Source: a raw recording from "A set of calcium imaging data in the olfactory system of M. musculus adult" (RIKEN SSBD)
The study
The authors use in vivo two-photon GCaMP imaging of olfactory sensory neurons, their axon terminals in bulb glomeruli, and mitral/tufted cells, comparing activity during nasal airflow (natural breathing, artificial sniffing or continuous flow) and during odors at several dilutions.

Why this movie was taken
It is one trial of a series pairing valeraldehyde or benzaldehyde (1:100) with periodic or continuous airflow; another trial has the same caption. Here: valeraldehyde, periodic airflow, one artificial sniff per 0.6 s. Odor, dilution, airflow and cell type (mitral/tufted dendrites in glomeruli) are inferred from labels or the series. GCaMP variant not recorded. Both panels show the same 509 x 24 µm strip, 0.66 µm per pixel. Top: gray fluorescence (brighter when calcium rises), fixed contrast. Bottom: dF/F against the mean of 47-52 s, blurred 4 µm: black no change, red +30%, yellow +80%, white +150% or more, blue -25%, cyan -50%. 207 frames, 0.106 s apart, each the mean of 3 scans, 47.0-68.8 s of a 76 s recording. Odor onset is not recorded; about 54 s is inferred from other trials. No motion or bleaching correction, so tissue shifts can mimic signal changes; detector offset not subtracted.

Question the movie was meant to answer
Does fluorescence change along the strip with the sniff cycle or around the odor period, and if so where, when and in which direction?

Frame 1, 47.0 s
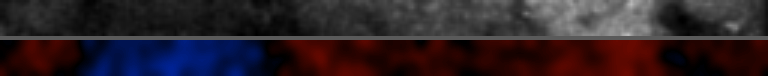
The mouse olfactory bulb receives smell input in glomeruli, where axons of sensory neurons expressing the same odorant receptor excite the apical dendritic tufts of mitral and tufted cells, while periglomerular and short-axon cells inhibit locally and between glomeruli. GCaMP, probably in those tufts, brightens as spikes and synaptic input raise calcium. Airflow alone can drive this circuit, because in other work many sensory neurons respond to mechanical force as well as odor. Here artificial sniffs arrive every 0.6 s, and valeraldehyde will probably join them near 54 s, testing whether odor adds to, overrides or suppresses the airflow rhythm in each glomerulus.

Before the expected odor, the tissue is already uneven. One stretch about 90 µm long, the size of a glomerulus, is brightest, through denser dendrites, more indicator or higher resting calcium, and borders a dark gap that may be a vessel or cell bodies without indicator. A dim stretch about 120 µm long sits roughly 10% below its own 47-52 s mean, while its neighbours sit 5-10% above theirs. Its sharp limits suggest a glomerular unit at a low point of ongoing activity, perhaps out of phase with the others. A single frame cannot separate sniff coupling from slow drift or tissue movement.

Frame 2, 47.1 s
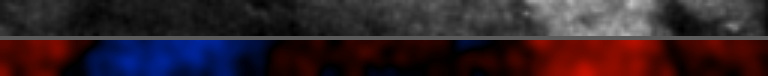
The brightest glomerulus gains calcium while the long middle stretch beside it loses some, so these units are not moving together. Within 0.1 s, fluorescence across the bright stretch climbs from roughly 10% above its 47-52 s mean to about 17%. The rise fills the stretch up to the dark gap, as expected if mitral and tufted cells sharing one glomerulus receive a common burst of excitation and calcium enters their tufts together. Sensory axons driven by an airflow pulse could supply that burst, but the sniff phase is unknown here.

The middle stretch meanwhile sinks back to about its mean, probably as calcium is cleared after earlier activity, and the dim stretch stays about 10% low. These opposite directions argue against a uniform brightness change, though focus shift could still contribute. A repeat about 0.6 s later would support sniff coupling; one step cannot.

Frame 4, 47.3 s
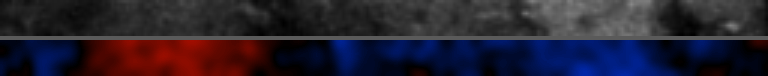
The glomeruli trade places: the stretch that was quiet becomes active as its neighbours fall. In about 0.2 s the dim stretch climbs from roughly 10% below its mean to about 13% above, while the brightest glomerulus falls from about 17% above to about 11% below and the flanking dendrites also sink. Midway, all sit near their means, so rise and fall run together. This supports the earlier guess of nearly opposite phases and weakens slow drift as an explanation.

Probably each airflow pulse excites the glomeruli at different delays. In other work tufted and mitral cells lock differently to the sniff even without odor (PMC7378796), and local inhibition may help set such timing, so a late-phase glomerulus could rise as early ones clear calcium. The drop is quick for GCaMP, so a fast variant or some focus shift may contribute; the dark gap and the small bright structure beside it stay put, arguing against a large sideways shift. A swing this quick fits within a 0.6 s sniff, but no repeat has been seen yet.

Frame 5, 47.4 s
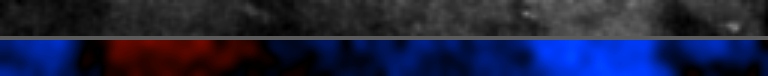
The brightest glomerulus keeps emptying of calcium, and the late glomerulus now begins to follow. The bright one drops from about 11% below its mean to about 23% below, nearly uniformly up to the dark gap, so its mitral and tufted dendrites probably share a pause in excitation while calcium is pumped out. Because the reference averages over several sniffs, this is a trough of the ongoing rhythm, not necessarily suppression below rest. Fine texture inside the glomerulus fades in place, arguing against sideways movement, though not against a focus change.

The late glomerulus slips from about 13% above its mean to about 6%, retreating at its edges, while the outer flanks sink further. Since both glomeruli now fall together, they are not in exact antiphase: the late one lags by roughly 0.2 s. The bright glomerulus took about 0.3 s from high to low, half of a 0.6 s sniff, but a second rise is still needed.

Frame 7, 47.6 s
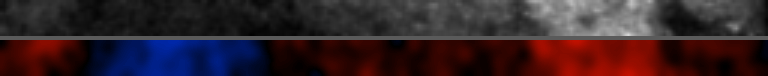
The brightest glomerulus refills with calcium, giving the second rise the earlier notes were waiting for. It climbs from about 23% below its mean to roughly 18% above in 0.2 s, while the late glomerulus drains from about 6% above to about 10% below. This nearly restores the 47.0 s pattern about 0.6 s later, as expected if each artificial sniff re-excites the mitral and tufted dendrites. One cycle is still thin evidence.

The long middle stretch leads: it is already about 5% above its mean when the bright glomerulus is only partway up, and gains no more afterwards. The outer flank, on the far side of the late glomerulus, rises together with the bright one although more than 300 µm separates them. So there are probably three phases, an early middle stretch, the bright glomerulus with the flanks, and the late glomerulus, perhaps reflecting different receptor sensitivity to airflow or different local inhibition. Such staggered timing and opposite directions argue against a uniform brightness change, though local focus shifts in step with airflow remain possible.

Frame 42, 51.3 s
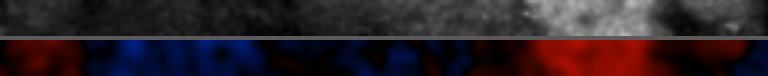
The airflow rhythm holds steady: about six sniffs after the last note, the glomeruli still rise and fall in the same order, with similar swings. The brightest glomerulus falls from 15-20% above its mean to about 25% below, then recovers to roughly 20% above within 0.6 s, so its mitral and tufted dendrites show no obvious adaptation. Such persistence supports repeated sniff-locked excitation, probably from flow-sensitive sensory axons, and gives a stable baseline before the expected odor.

The middle stretch clearly leads: it peaks while the bright glomerulus is only back at its mean, then sinks to or just below its own mean while the bright one remains high. The glomerulus called "late" peaks 0.2-0.3 s after the bright one, close to half a cycle. Without a known sniff onset, it could equally be early in the next sniff, so "late" is only relative. Fine structure stays in place, but airflow-locked focus shifts remain possible.

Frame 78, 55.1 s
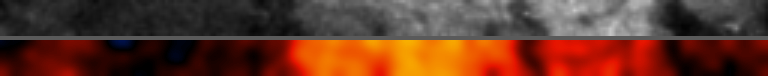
Valeraldehyde has probably reached the epithelium and now drives selected glomeruli far harder than airflow did. At 54.5 s the middle stretch and brightest glomerulus are still about 10% and 15% below their means; within 0.2-0.3 s, mitral and tufted dendrites in the middle stretch reach about 135% above, 150% or more in places, and those in the brightest glomerulus nearly 100%. The middle stretch swung only weakly with airflow, so odor and airflow sensitivity need not match. By 55.1 s, when the first response has decayed furthest, these units remain about 50% and 25% above their means: calcium has not fully cleared and can add to the next sniff.

The "late" glomerulus gains only about 37%, near the others' peak rather than 0.2-0.3 s after it, then returns close to its mean. Odor may have shifted its timing, or neighbours' out-of-focus light may contribute. The outer flank rises by nearly 20% and stays about 10% up at 55.1 s, where its airflow rhythm would have taken it about 10% below, so odor has overridden that rhythm too. Sharp borders, stable texture and a persistently dark gap argue against movement. Darker seams suggest the middle stretch may hold more than one glomerulus.

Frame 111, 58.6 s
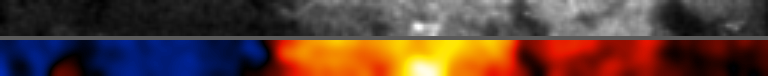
About four seconds into the likely odor response, the bulb has sorted its glomeruli into strongly excited ones and ones that have lost their airflow response. The middle stretch swings between about 30% above its mean and 110-125% above, so its mitral and tufted dendrites keep calcium between sniffs. The brightest glomerulus peaks near 80% but falls back to about its mean each cycle, so its drive is weaker or its clearance more complete.

The "late" glomerulus has lost its early gain and now moves only between about its mean and 11% below. Its troughs are no deeper than they were with airflow alone; what is missing is the rise above the mean. It still dips around the time the others peak, but its small rhythm comes about 0.15 s later in the sniff than before odor. Inhibition between glomeruli, known from short-axon cells in other work (PMC7304284), or odor adapting its airflow-sensitive axons, could explain this; neighbours' stray light would raise its signal instead. The outer flank has also nearly stopped following the sniffs and sits about 5% below its mean.

Within the middle stretch, a pair of adjacent compact structures, each roughly 10 µm across and faint before, now stays about 100% up even at the trough, where the surrounding dendrites are only about 30% up. At 55.8 s their trough was about 45%, so they have been accumulating calcium over successive sniffs. They are probably juxtaglomerular cell bodies or thick dendrites; stable surroundings argue against movement.

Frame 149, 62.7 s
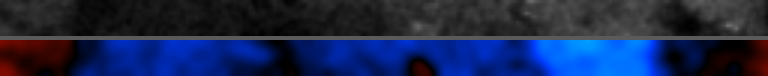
Excitation has ended and the formerly excited glomeruli have fallen below their pre-odor level, although the sniffs evidently continue. After a last peak at 60.2 s, the middle stretch and brightest glomerulus passed below their means within about 0.7 s. The brightest glomerulus now stays about 33-42% below its 47-52 s mean all through a sniff, under even its old trough of just over 20%, and its swing has shrunk from about 40% to about 10%. The middle stretch sits 10-20% below, nearly flat. The "late" glomerulus still rises to about its mean and sinks about 15% below once per cycle, after the far flank as before. That flank had sunk to about 20% below by 61.1 s and regained its rhythm from about 61.9 s, so airflow is still reaching the epithelium.

Valeraldehyde has probably been switched off, though its offset is unrecorded. In other work, odor and airflow share the cAMP cascade in sensory neurons (PMC12506969), so adapted axons could lose their airflow drive too; lingering inhibition or mitral cell afterhyperpolarization could add to this. The middle stretch may fall less because it had little airflow-driven calcium to lose. Its compact structures cleared more slowly, over more than a second, and are now near their pre-odor level while the dendrites around them lie below theirs. Sharp borders and persistent landmarks argue against bleaching or sideways drift, less so against focus change.

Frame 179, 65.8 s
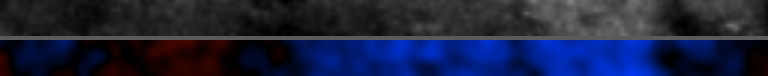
The brightest glomerulus has regained most of its sniff response, so its post-odor silence was temporary. Its mitral and tufted dendrites now climb from about 30% below the 47-52 s mean to roughly that mean within 0.2-0.3 s, then fall again. The swing is several times that at 62.7 s and about three quarters of the original 40%, though both peak and trough remain lower than before odor. Probably flow-sensitive axons are recovering from adaptation, or inhibition is lifting. This recovery shows that bleaching alone cannot explain the lost rhythm, although bleaching, focus change or lingering suppression could contribute to the remaining offset.

The "late" glomerulus again peaks near the bright one's trough, but it swings only from about 15% below its mean to about its mean or slightly above, less than before odor. The middle stretch stays roughly 7-13% low with weak modulation, so recovery differs between units. Its compact structures are no longer elevated, fitting slow calcium clearance.

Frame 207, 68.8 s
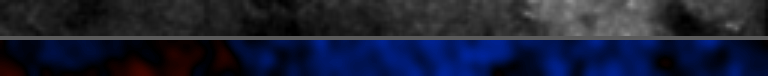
The airflow rhythm is back almost to its pre-odor strength in the brightest glomerulus, whose mitral and tufted dendrites now swing from about 27% below the 47-52 s mean to about 8% above within 0.3 s. Its peak is higher than at 65.8 s, as expected if sensory axons are shedding adaptation or inhibition is lifting. Continuing bleaching would not raise that peak.

Recovery remains unequal. The "late" glomerulus still opposes the bright one, but its peaks barely reach its mean, and the middle stretch stays about 4-13% low with weak modulation. The far flank is back to its full range, about 10% either side of its mean, peaking with, or one frame before, the bright glomerulus. Its unchanged level argues against bleaching across the whole strip, so the lower level of the other units is more likely local, from lingering suppression, adaptation or a small focus change.

Overall, fluorescence follows the sniffs with unit-specific timing; the probable odor period adds strong excitation in some glomeruli and weakens the airflow response in others, followed by slow recovery. Sniff-locked focus shifts may still contribute.

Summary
Within each glomerulus, sensory axons excite mitral and tufted dendrites while local interneurons inhibit them; GCaMP, probably in those dendrites, reports the calcium outcome. From 47.0 s, airflow alone drove a 0.6 s rhythm. The brightest glomerulus swung about 40% in step with the outer flank, the "late" one followed 0.2-0.25 s behind, nearly opposite, and the middle stretch swung weakly and led by about 0.1 s. At about 54.6 s, probably when valeraldehyde arrived, the middle stretch reached about 135% above its mean and the brightest glomerulus nearly 100%. Ten sniff-spaced peaks followed until 60.2 s, falling only to about 117% and 77%, so adaptation was modest; the middle stretch kept calcium between sniffs. The "late" glomerulus gained briefly, then lost most of its airflow rise, and the flank nearly lost its rhythm. Excitation decayed within roughly a second. At 62.7 s the brightest glomerulus was 33-42% below its mean and almost without rhythm. It swung strongly again by 65.8 s and almost normally by 68.8 s, while the middle stretch stayed slightly low. Because detector offset was not removed, percentages are best compared within a unit.

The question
Yes: fluorescence changes with both the sniff cycle and the probable odor period, differently in each unit. Opposite swings at 47.0 and 47.3 s, repeated at every sniff before odor, show sniff coupling, clearest in the brightest and "late" glomeruli. In a continuous-airflow trial of the same field this rhythm is absent before odor, so airflow pulses cause it. From about 54.6 to 60.5 s, fluorescence rises strongly in the middle stretch and brightest glomerulus, with sniff peaks on top, while the "late" one loses its rise above the mean without falling below its airflow troughs. Afterwards (62.7 s) the brightest glomerulus falls below baseline and its rhythm recovers by 68.8 s. A second valeraldehyde trial repeats these changes closely. The movie answers where, when and in which direction clearly, but cause only partly: odor timing is inferred. Sideways movement locked to the sniff is below 0.1 µm and the flank's unchanged level argues against general bleaching, but focus shifts in step with airflow are not excluded.

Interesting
1. The brightest glomerulus lost its airflow rhythm after odor while the "late" one kept a reduced rhythm. After benzaldehyde, in another trial, the bright one's rhythm had not returned by 68.8 s. With continuous airflow it also dipped about 20% after valeraldehyde, although it had no sniff rhythm to lose. Adapted sensory axons or lingering inhibition could explain this. I am sure of the loss, unsure of the cause. Image axon terminals with a different indicator, with and without GABA receptor blockers, varying odor duration.

2. The "late" glomerulus rises nearly opposite its neighbours, and during odor its rhythm weakens and shifts about 0.15 s later. With continuous airflow, valeraldehyde instead raises it about 70% at first and keeps it above its mean, so odor does not simply inhibit it; the two trials differ in airflow pattern. Inhibition between glomeruli might set both timing and loss, or its axons may respond to airflow at a different delay and adapt. Timing is well supported, mechanism speculative. Record sniff pressure, vary sniff interval, and silence short-axon or periglomerular cells; a calcium-insensitive fluorophore would control for focus shifts.

3. A pair of compact structures, each about 10 µm across, within the middle stretch built up calcium over successive odor sniffs, with troughs rising from about 45% to about 100%, and took more than a second to return to their pre-odor level, two to three times slower than the dendrites around them. They may be juxtaglomerular cell bodies clearing calcium slowly. Identity is uncertain, since they could be thick dendrites. Take a z-stack with a cell-type marker and compare their decay across repeated trials.

